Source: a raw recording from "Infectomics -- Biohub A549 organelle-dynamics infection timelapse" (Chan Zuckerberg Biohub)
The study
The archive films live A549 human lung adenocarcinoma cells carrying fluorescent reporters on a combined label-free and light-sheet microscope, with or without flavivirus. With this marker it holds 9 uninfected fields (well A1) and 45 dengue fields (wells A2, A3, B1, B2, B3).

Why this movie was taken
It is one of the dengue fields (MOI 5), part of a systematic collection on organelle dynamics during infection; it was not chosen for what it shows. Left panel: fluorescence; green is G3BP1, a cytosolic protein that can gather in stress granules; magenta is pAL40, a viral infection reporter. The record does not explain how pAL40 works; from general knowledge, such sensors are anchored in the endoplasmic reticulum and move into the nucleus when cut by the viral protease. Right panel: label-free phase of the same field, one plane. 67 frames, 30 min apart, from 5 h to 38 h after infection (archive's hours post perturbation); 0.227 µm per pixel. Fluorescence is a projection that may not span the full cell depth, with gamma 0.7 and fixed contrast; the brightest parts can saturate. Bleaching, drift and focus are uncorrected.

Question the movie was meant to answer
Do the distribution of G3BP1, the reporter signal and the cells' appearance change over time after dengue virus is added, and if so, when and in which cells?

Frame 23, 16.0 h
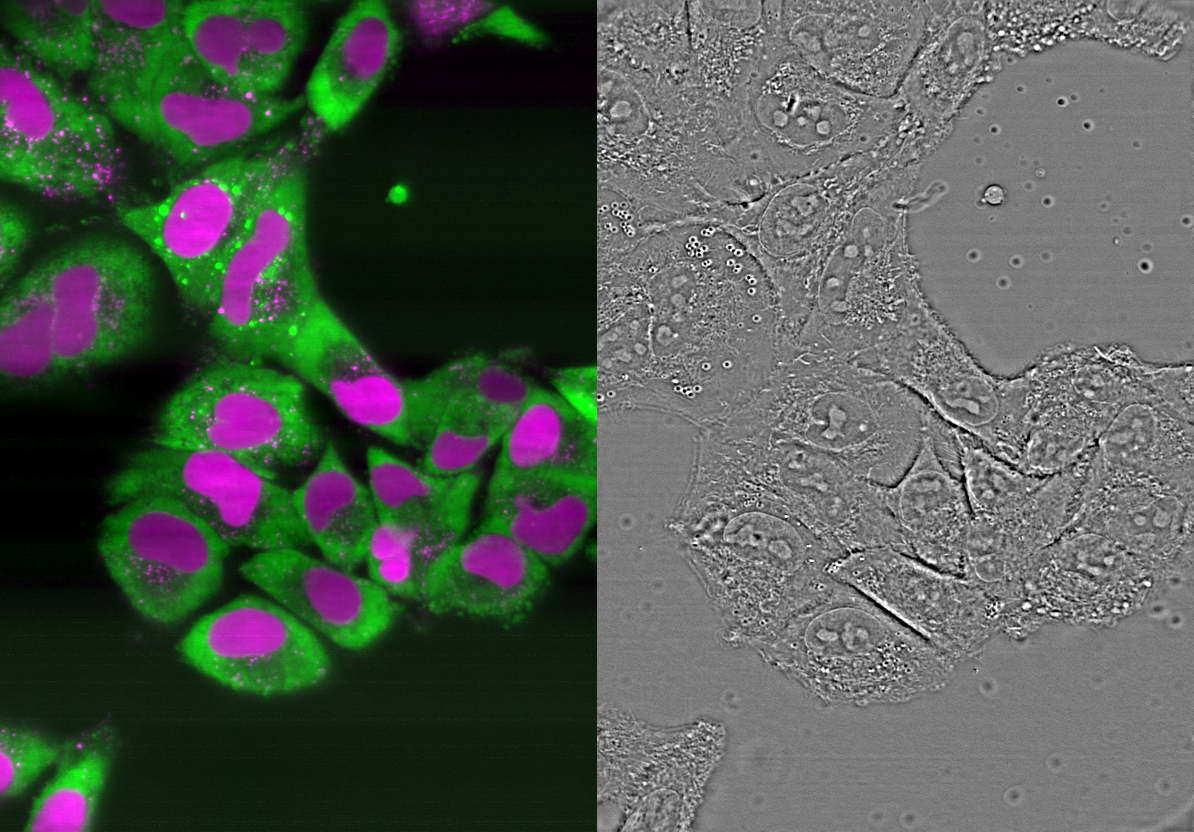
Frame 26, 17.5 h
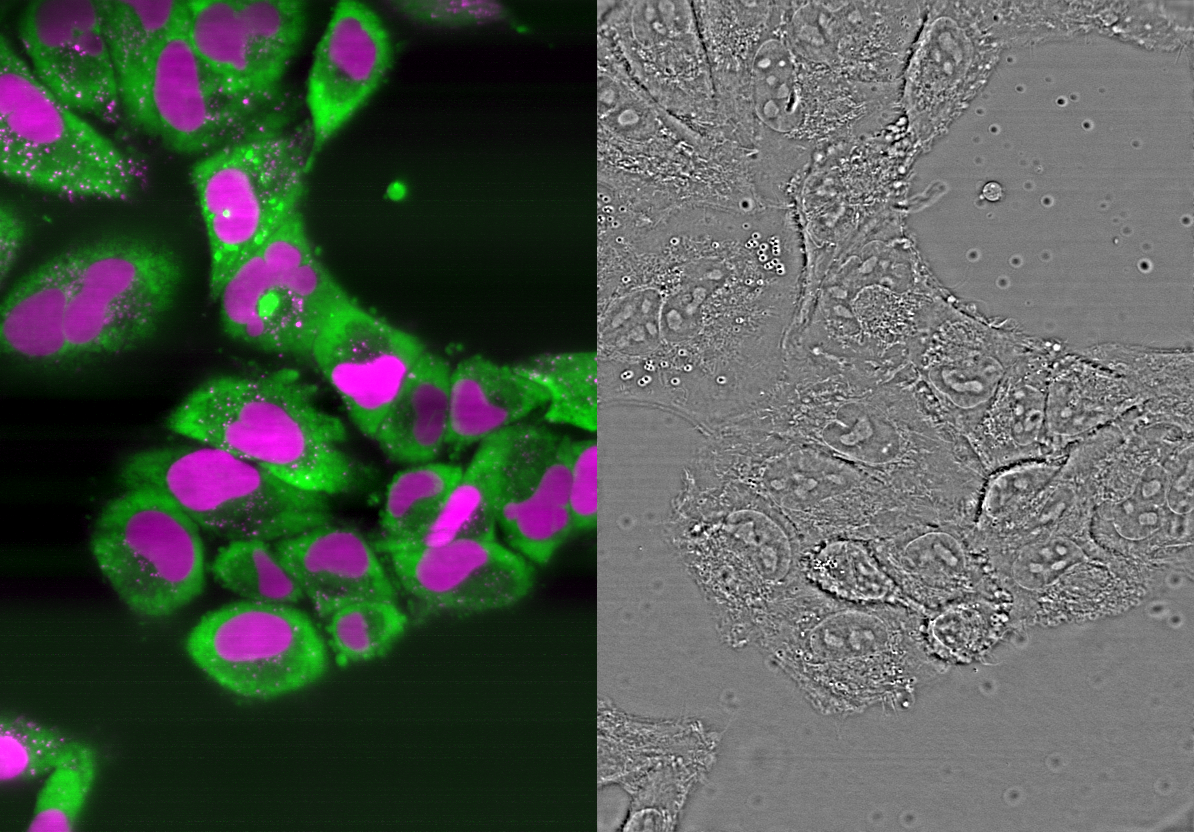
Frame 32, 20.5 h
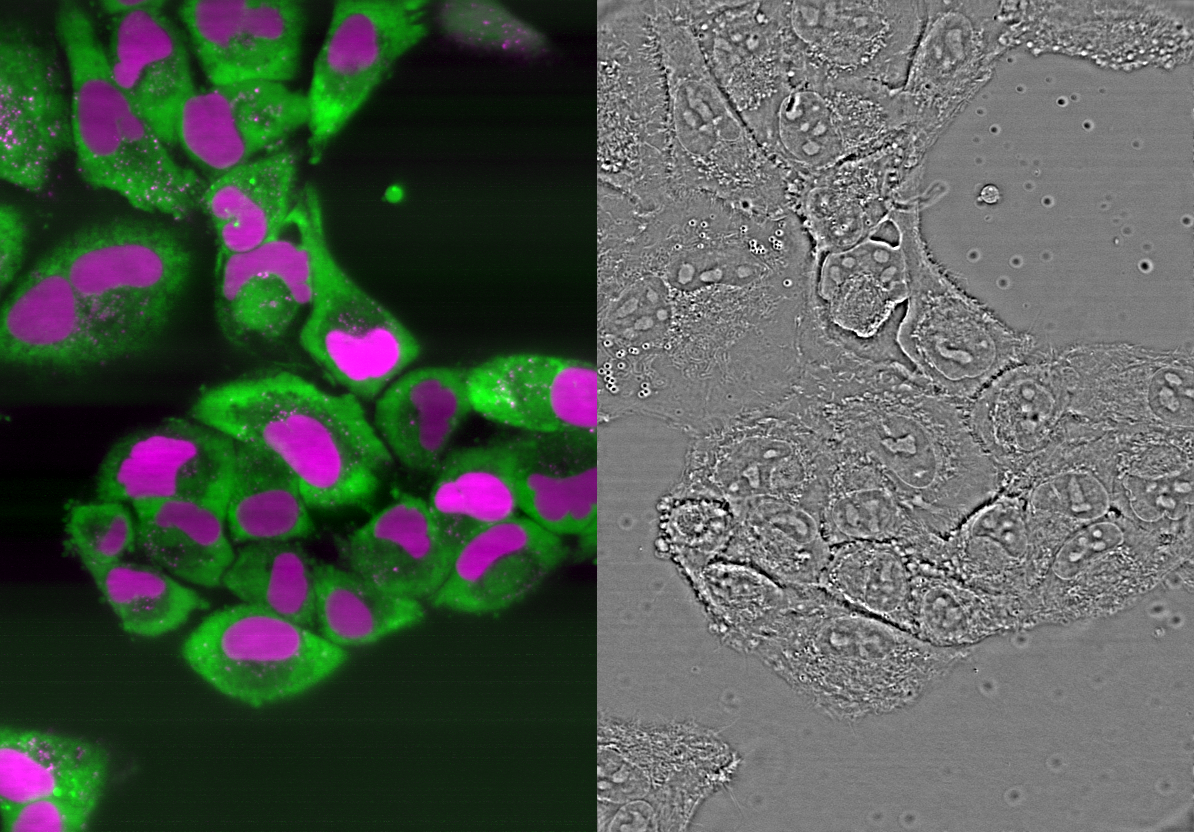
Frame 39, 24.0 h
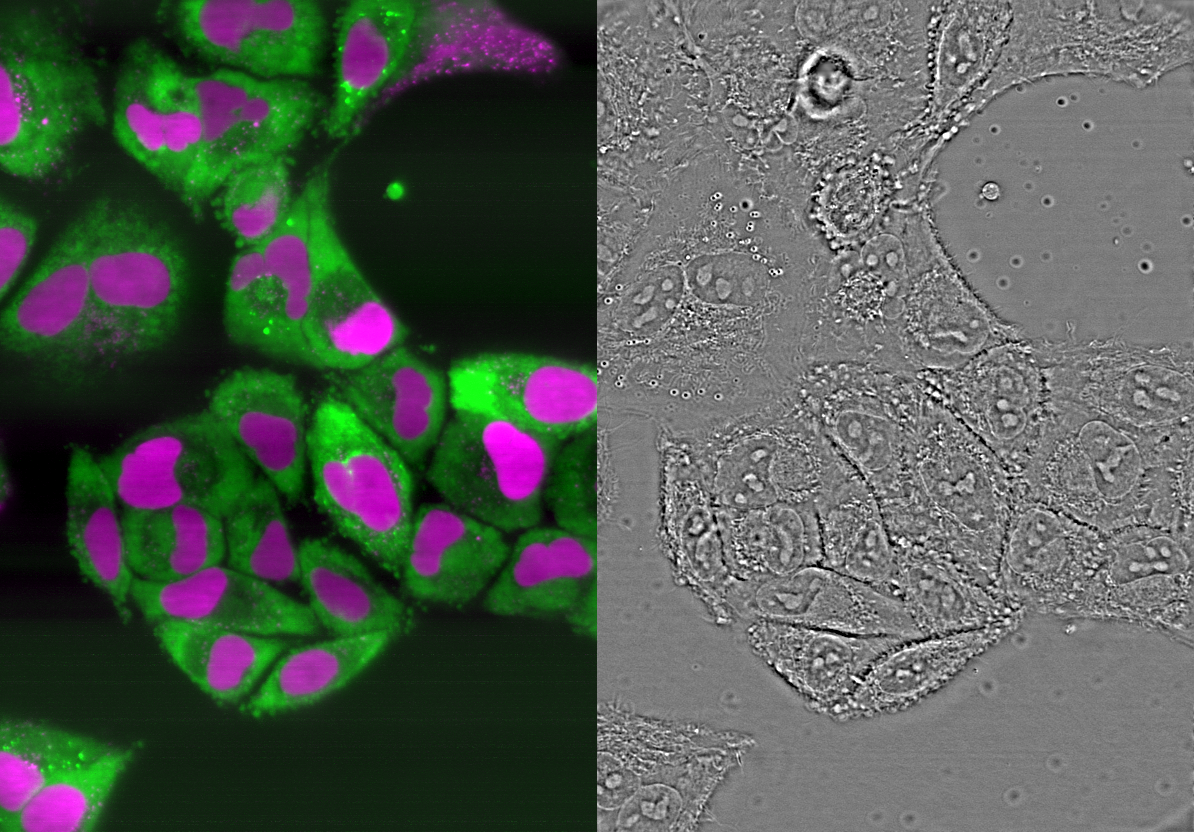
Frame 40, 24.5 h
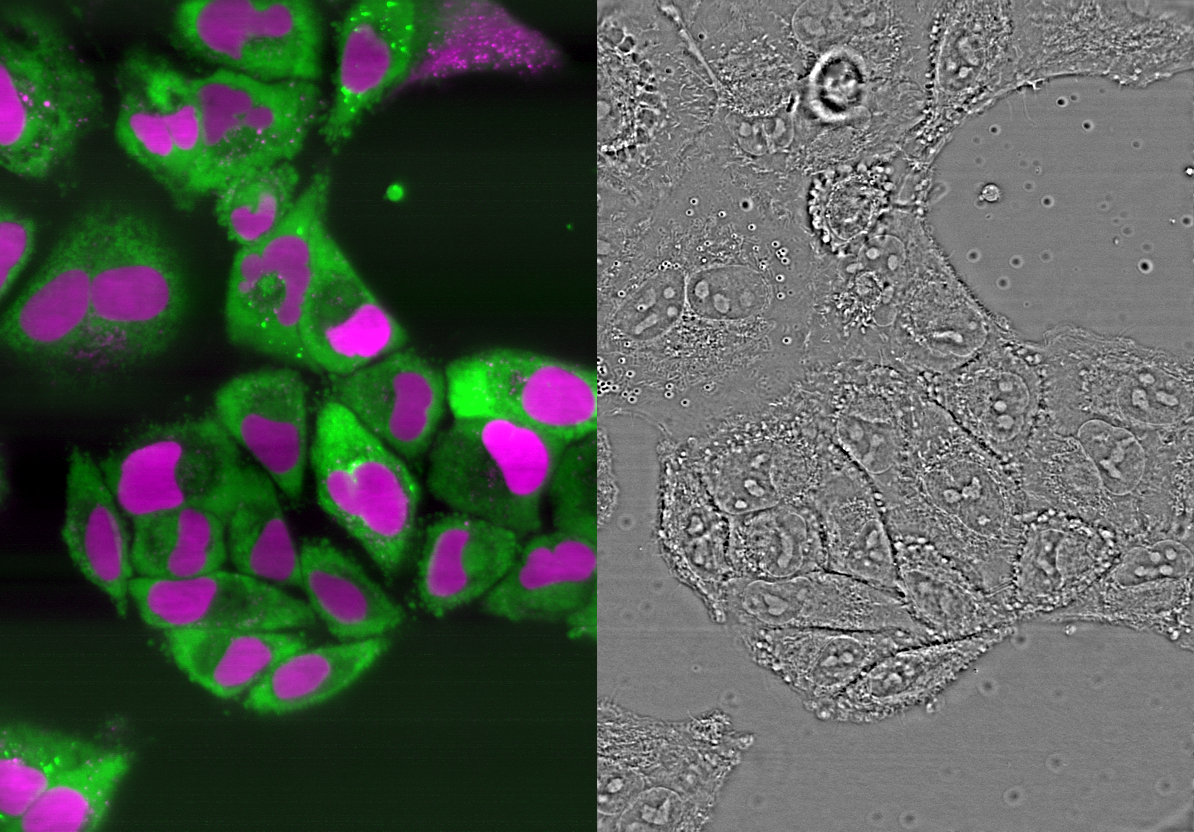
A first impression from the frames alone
A cell with prolonged granules, nuclear lobing and near-death contraction recovers and divides. Seen: this cell forms G3BP1 bodies from 15-16 h, its nucleus lobes at about 19.5-21 h, and it shrinks and beads at 24-25.5 h, then re-spreads by 27.5 h. Continuous position through 28.5-30 h suggests it is the same cell that rounds at 31.0 h and splits by 31.5 h; the notes treat the two separately. Inference: a strongly reporter-positive cell can pass through translational stress and an apoptosis-like shape, then complete mitosis. This may be recovery resembling anastasis, or simply contraction without caspase activation.

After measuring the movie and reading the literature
Infected cell shrinks, blebs, re-spreads, then divides
One dengue-reporter-positive cell that had shown granules shrank and grew surface blebs for about six hours, flattened again and then divided in two; the shrinkage looks like reversible blebbing, and whether the cell was ever dying could not be tested.

The tests that would decide whether this cell was dying, a caspase reporter and a translation readout, cannot be run on these data. What can be tested is identity and sequence.

Followed at every 30-minute frame, it is one cell (1 of 1). A G3BP1 spot in or on its nucleus persists from 15 to about 22 h, its neighbours keep their positions, and the large jump at 25 h is a shift of the whole field. The proposed refutation, an identity swap between 25.5 and 31 h, does not occur.

The nucleus carries reporter by 12-13 h. Round G3BP1 bodies are present at 15 h and fade after about 21-22 h, hours before division (by eye, since the automatic count failed). The nucleus notches and lobes. From about 22 to 27.5 h the cell is compact with a rim of blebs, its footprint falling from roughly 500 to 165-200 µm²; at 28 h it is spread again. At 31.0 h it rounds, at 31.5 h there are two bodies, at 32 h two reporter-positive nuclei. The lower daughter is followed to 38 h and the upper probably so; both end vacuolated.

The near-death reading is the weak part. The one neighbour seen to die does so abruptly, fragmenting and losing its contents within 30-90 minutes. Our cell stays attached and bounded for hours. In another well, two of two cells followed bleb, smooth out, bleb for hours, smooth out and bleb again, though neither divided. At least two uninfected cells show bleb rims that disappear, more mildly. Reversible contraction is the better inference; a death programme is not excluded.

Projection could have produced part of the nuclear shrinkage, from about 190 to 35 µm²: edges are sometimes soft, a dim second lobe appears, and the daughters hold more reporter than the mother appeared to. It cannot explain all of it easily, because phase also shows a small nucleus and the reporter total does not return to its earlier level. It cannot produce the re-spreading or the division, which phase also shows. The reporter does not mark chromatin, so condensation is not established.

Recovery after shrinkage, blebbing and caspase activation is known (PMC6170572), virus-induced contraction and blebbing are common (PMC5425256, abstract), and a similar dengue reporter is published (PMC9640912). The dataset has no paper. What remains is one well-resolved case in which earlier granules and contraction did not prevent division; no rate can be given.

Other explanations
1. Anastasis (recovery after executioner caspase activation), about 6%. For: shrinkage, blebbing, small nucleus, recovery. Against: hours-long stable blebbing, cycling in A2, blebbing without virus, no fragmentation. Needs a caspase reporter; cannot be run here.
2. Identity swap, about 2%. Test run: frame-by-frame tracking, none found.
3. Nuclear shrinkage exaggerated by the projection slab, about 60% as a contributor (not exclusive with the others). For: fuzzy nuclear edges at frames 34-38, dim second lobe at 47-51; integrated reporter about 21 at frame 51 but 43-57 in the two daughters at 56-57. Against: phase at frames 42-46 also shows a small nucleus; the daughters' total stays well below the 120-144 before contraction, so real loss is also possible; new reporter release could raise the later total.
4. Rounding ahead of mitosis, under 5%. Began 9 h earlier with a bounded nucleus and ended in full re-spreading.
5. Light or crowding stress as trigger: not excluded. Uninfected movies share the schedule and showed only milder blebbing, but rates were not counted.

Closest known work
Nearest opened: PMC6170572 (passages read), anastasis review: cells recover after shrinkage, blebbing, nuclear condensation and caspase activation, typically after a stimulus such as ethanol is washed out. Same shape sequence; here no washout and no caspase marker, and similar blebbing cycles in A2.
PMC9640912 (passages read): FlavER, an ER-anchored dengue protease reporter with nuclear translocation from about 8 h in live cells. Same kind of reporter and virus; passages returned mention no granules, contraction or division of positive cells.
PMC5425256 (abstract only): RhoC/ROCK contraction by vaccinia F11; says contraction and blebbing are common in virus cytopathic effect.
PMC5655817, PMC4355673 (abstracts only): anastasis definition; CaspaseTracker.
PMC6613768 (abstract only): flaviviruses limit stress granules.
Left as new: one tracked cell joining granules, hours of contraction and later division under a dengue reporter.

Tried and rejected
First automatic nuclear tracker jumped to the neighbour at frames 31-40; replaced by seeds in every frame with contours shown. Early backward tracking in a check discarded. Automatic granule count not specific: blebs and neighbours register as peaks, so it neither supports nor refutes the granule timing. Looked for an identity swap at frames 23-24, 40-42 and 46-53: none. A2 gave contraction and recovery in 2 cells but no division, which does not support the full sequence as a repeated pattern. B1, A3 and A1_000001 not tracked cell by cell, so no rates. Searches 31, 35 and 36 found no report of granule-bearing dengue-infected cells dividing, but hits were mostly off-topic: weak evidence of absence.

